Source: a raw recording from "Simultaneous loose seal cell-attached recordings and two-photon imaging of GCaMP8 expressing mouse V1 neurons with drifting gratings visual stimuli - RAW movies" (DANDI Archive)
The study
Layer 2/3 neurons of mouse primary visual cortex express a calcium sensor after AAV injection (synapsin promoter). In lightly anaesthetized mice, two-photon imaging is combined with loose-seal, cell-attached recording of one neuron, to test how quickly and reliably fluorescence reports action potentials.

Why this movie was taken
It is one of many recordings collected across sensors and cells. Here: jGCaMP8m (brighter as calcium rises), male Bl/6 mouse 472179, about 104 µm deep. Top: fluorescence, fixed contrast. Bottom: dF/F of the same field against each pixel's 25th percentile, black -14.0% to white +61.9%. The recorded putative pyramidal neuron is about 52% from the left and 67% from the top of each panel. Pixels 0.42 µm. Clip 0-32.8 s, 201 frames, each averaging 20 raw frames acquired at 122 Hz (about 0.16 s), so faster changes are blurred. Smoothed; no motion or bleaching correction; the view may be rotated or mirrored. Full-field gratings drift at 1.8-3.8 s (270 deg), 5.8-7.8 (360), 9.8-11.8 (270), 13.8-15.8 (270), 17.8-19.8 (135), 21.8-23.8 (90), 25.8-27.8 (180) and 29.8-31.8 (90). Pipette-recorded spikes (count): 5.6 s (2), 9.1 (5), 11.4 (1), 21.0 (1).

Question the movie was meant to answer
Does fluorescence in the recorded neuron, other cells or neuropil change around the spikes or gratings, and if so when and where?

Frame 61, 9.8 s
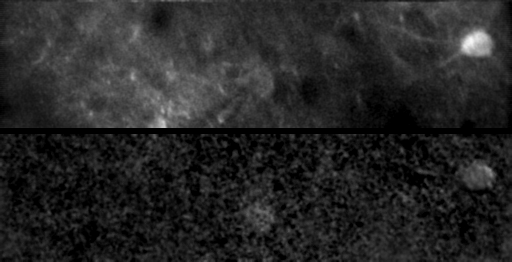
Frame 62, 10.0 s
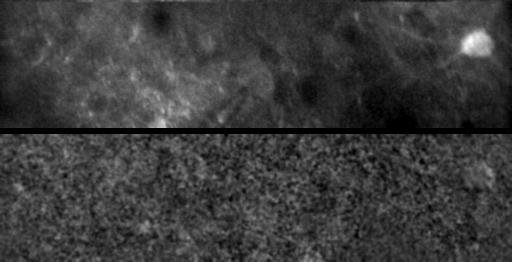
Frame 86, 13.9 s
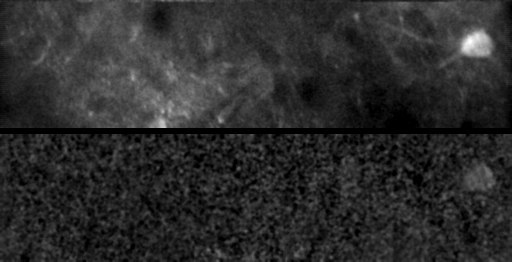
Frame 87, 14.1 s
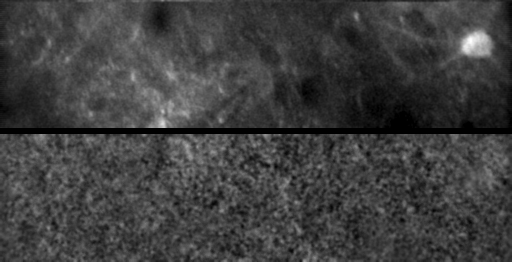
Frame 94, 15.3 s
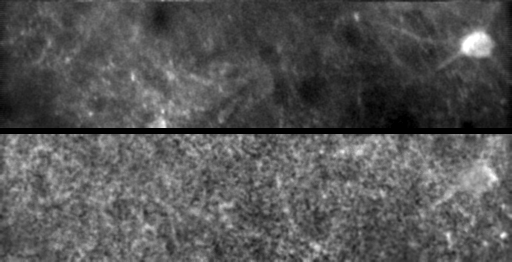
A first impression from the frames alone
Spots where the recorded neuron's branches lit up in the burst seem to brighten again while its soma is silent. Frames: at 9.3 s, just after five spikes, small separate segments light up beyond the main dendrite. By eye, spots in nearly the same places are bright at 8.4, 19.7, 29.0, 29.8 and 31.8 s, when the pipette lists no spike and the soma is flat. One is also bright at 5.6 s, with the spike pair. Known: cortical dendrites can have local synaptic or regenerative calcium events without somatic spikes. Inference: some of these could be branch events in the electrically recorded cell, where somatic silence can be checked. Another axon or dendrite crossing the same pixels is equally possible. The notes treat these spots only as unassigned neuropil.

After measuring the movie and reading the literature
Repeating bright spots are probably other cells' fibres
Three small spots beside one recorded neuron really do flash while it is silent, but two of them, and less surely the third, light up at the wrong moment to be its own branches and probably belong to other nerve fibres passing close by.

The deciding test, whether these spots follow every burst of the recorded neuron on a traced tree, cannot be run here: the clip holds one burst of five spikes. The dendrite control is inconclusive too. The visible dendrite has 0 spike-free events in 169 frames, but 57% of equal-sized shifted masks also have none.

The flashes are real. Tissue moves by less than half a pixel, and places A, B and C give 9, 5 and 9 events in 33 s, where shifted masks average 0.3 or fewer. Five of those 23 peaks fall at recorded spikes; 18 do not.

The best evidence about ownership is timing in the one burst. All four compartments measured along the visible soma and dendrite peak in frame 57 and fall to 27-56% in frame 58. All three spots instead are brighter in frame 58. B is absent in frame 57 (-0.02, noise 0.03) then 0.22; C goes from 0.09 to 0.26; A only from 0.19 to 0.25. With dendrite-like decay B would have been 0.56-0.81 in frame 57. Frame averaging blurs timing, but equally for the dendrite. This speaks clearly against B and C as back-propagation sites, and weakly against A.

Each spot also keeps its own compact shape: the frame 58 patterns match the off-spike averages better than all but 8 of 193 (A), 1 of 195 (B) and 2 of 195 (C) other frames. Outside the burst they are almost uncorrelated with soma and proximal dendrite; B and the distal dendrite reach 0.24.

Several results go the other way. A faint streak in frame 57 points from the dendrite to A, though 15 of 432 other lines are as bright. Four of 32 blind-defined nearby sites were active just after the burst, p=0.063, so common network drive is possible. A's order relative to the 5.6 s pair is unresolved, as the dendrite is already partly up in A's peak frame. In movie 822, from the same mouse, small events are twice as dense near the cell as far away, the reverse of the main movie.

What is seen is three spots with their own timing. That they are other neurons' axons or dendrites is my inference, about 88% for B, 85% for C and 70% for A, for this cell only. Three other movies have similar small events, but their branch masks are too small to test ownership.

The source paper notes strong jGCaMP8 neuropil signals and, in the passages read, does not analyse branches of patched cells. The nearest paper opened, Kerlin and colleagues, found independent dendritic events rare in layer 2/3, while citing studies that disagree. What remains is one cautionary example against assigning spots by proximity.

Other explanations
Branch events in the recorded neuron: about 15% for A, 6% for B, 8% for C. For: proximity; A is up in frame 57 (0.19), with a pattern correlation of 0.48 to its solo shape; a faint streak points from the dendrite to A in frame 57 (3.6 SD, shifted-mask p=0.0065), although 15 of 432 other starts and angles along the dendrite do as well and the line was picked by eye. Against: timing of B and C. A delayed local dendritic event is not strictly excluded.
Shared network drive recruiting fibres with the burst: about 25% as an addition. Four of 32 blind-defined sites within 45 px were active in frames 57-58 once the dendrite's own site was removed, p=0.063; 0.058-0.105 over six definitions. The earlier p=0.026 (5 of 33) counted the dendrite itself. Far sites 3 of 70, p=0.26. Following of spike times: A p=0.35, B 0.20, C 0.06.
Motion or focus: about 2% (shifts 0.4 px or less; sites fire separately; axial motion was not measured directly).
Noise, scaling or averaging: under 2% for the flashes.
Spine or astrocyte events: about 3%, not separable here.

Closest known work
Nearest opened: PMC6821494 (Kerlin 2019; passages). Same question with sparse labelling and soma plus contiguous dendrite imaged; most dendritic transients coincide with global events, and independent ones are rare, more so in L2/3 than in L5 tufts. Differs: motor cortex, behaving mice, no pipette. Its introduction also cites studies reporting frequent local dendritic spikes, so the literature is divided.
PMC6664352 (review; passages): without trunk signals, putative branch-specific signals may be misassigned.
PMC10060165 (source; passages): strong, fast neuropil signals; single spots not followed.
PMC6974354 and PMC8979587: abstracts only; related, different layer or question.
Left as new: only this one example, that three spots near a patched cell are poorly explained by its own spikes.

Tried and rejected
Frame 58 is not unusual field-wide (2 events; mean 0.48, maximum 4). My first near-site p=0.026 fell to 0.063 without the dendrite's own site. I first said A peaks before the soma and dendrite respond to the 5.6 s pair. That is weaker than stated: A is 1.4, 2.0 and 3.7 SD in frames 33-35, and the proximal dendrite is already partly up in frame 35 (0.063) before its peak in 36, so order is unresolved. C is 5.5 SD in frame 128, just before the 21.0 s spike, and 1.9 SD in 127.
Effect of processing: the 20-frame average blurs onset by up to 0.16 s and spike times fit only to about half a frame, but the dendrite went through the same average, and peaks one frame earlier than B and C. Percentile baselines and 8-bit contrast scale amplitudes; a check uses a local pre-burst baseline from inverted display values. The 33 s excerpt limits the test to one burst. The first registration script failed and was rewritten.

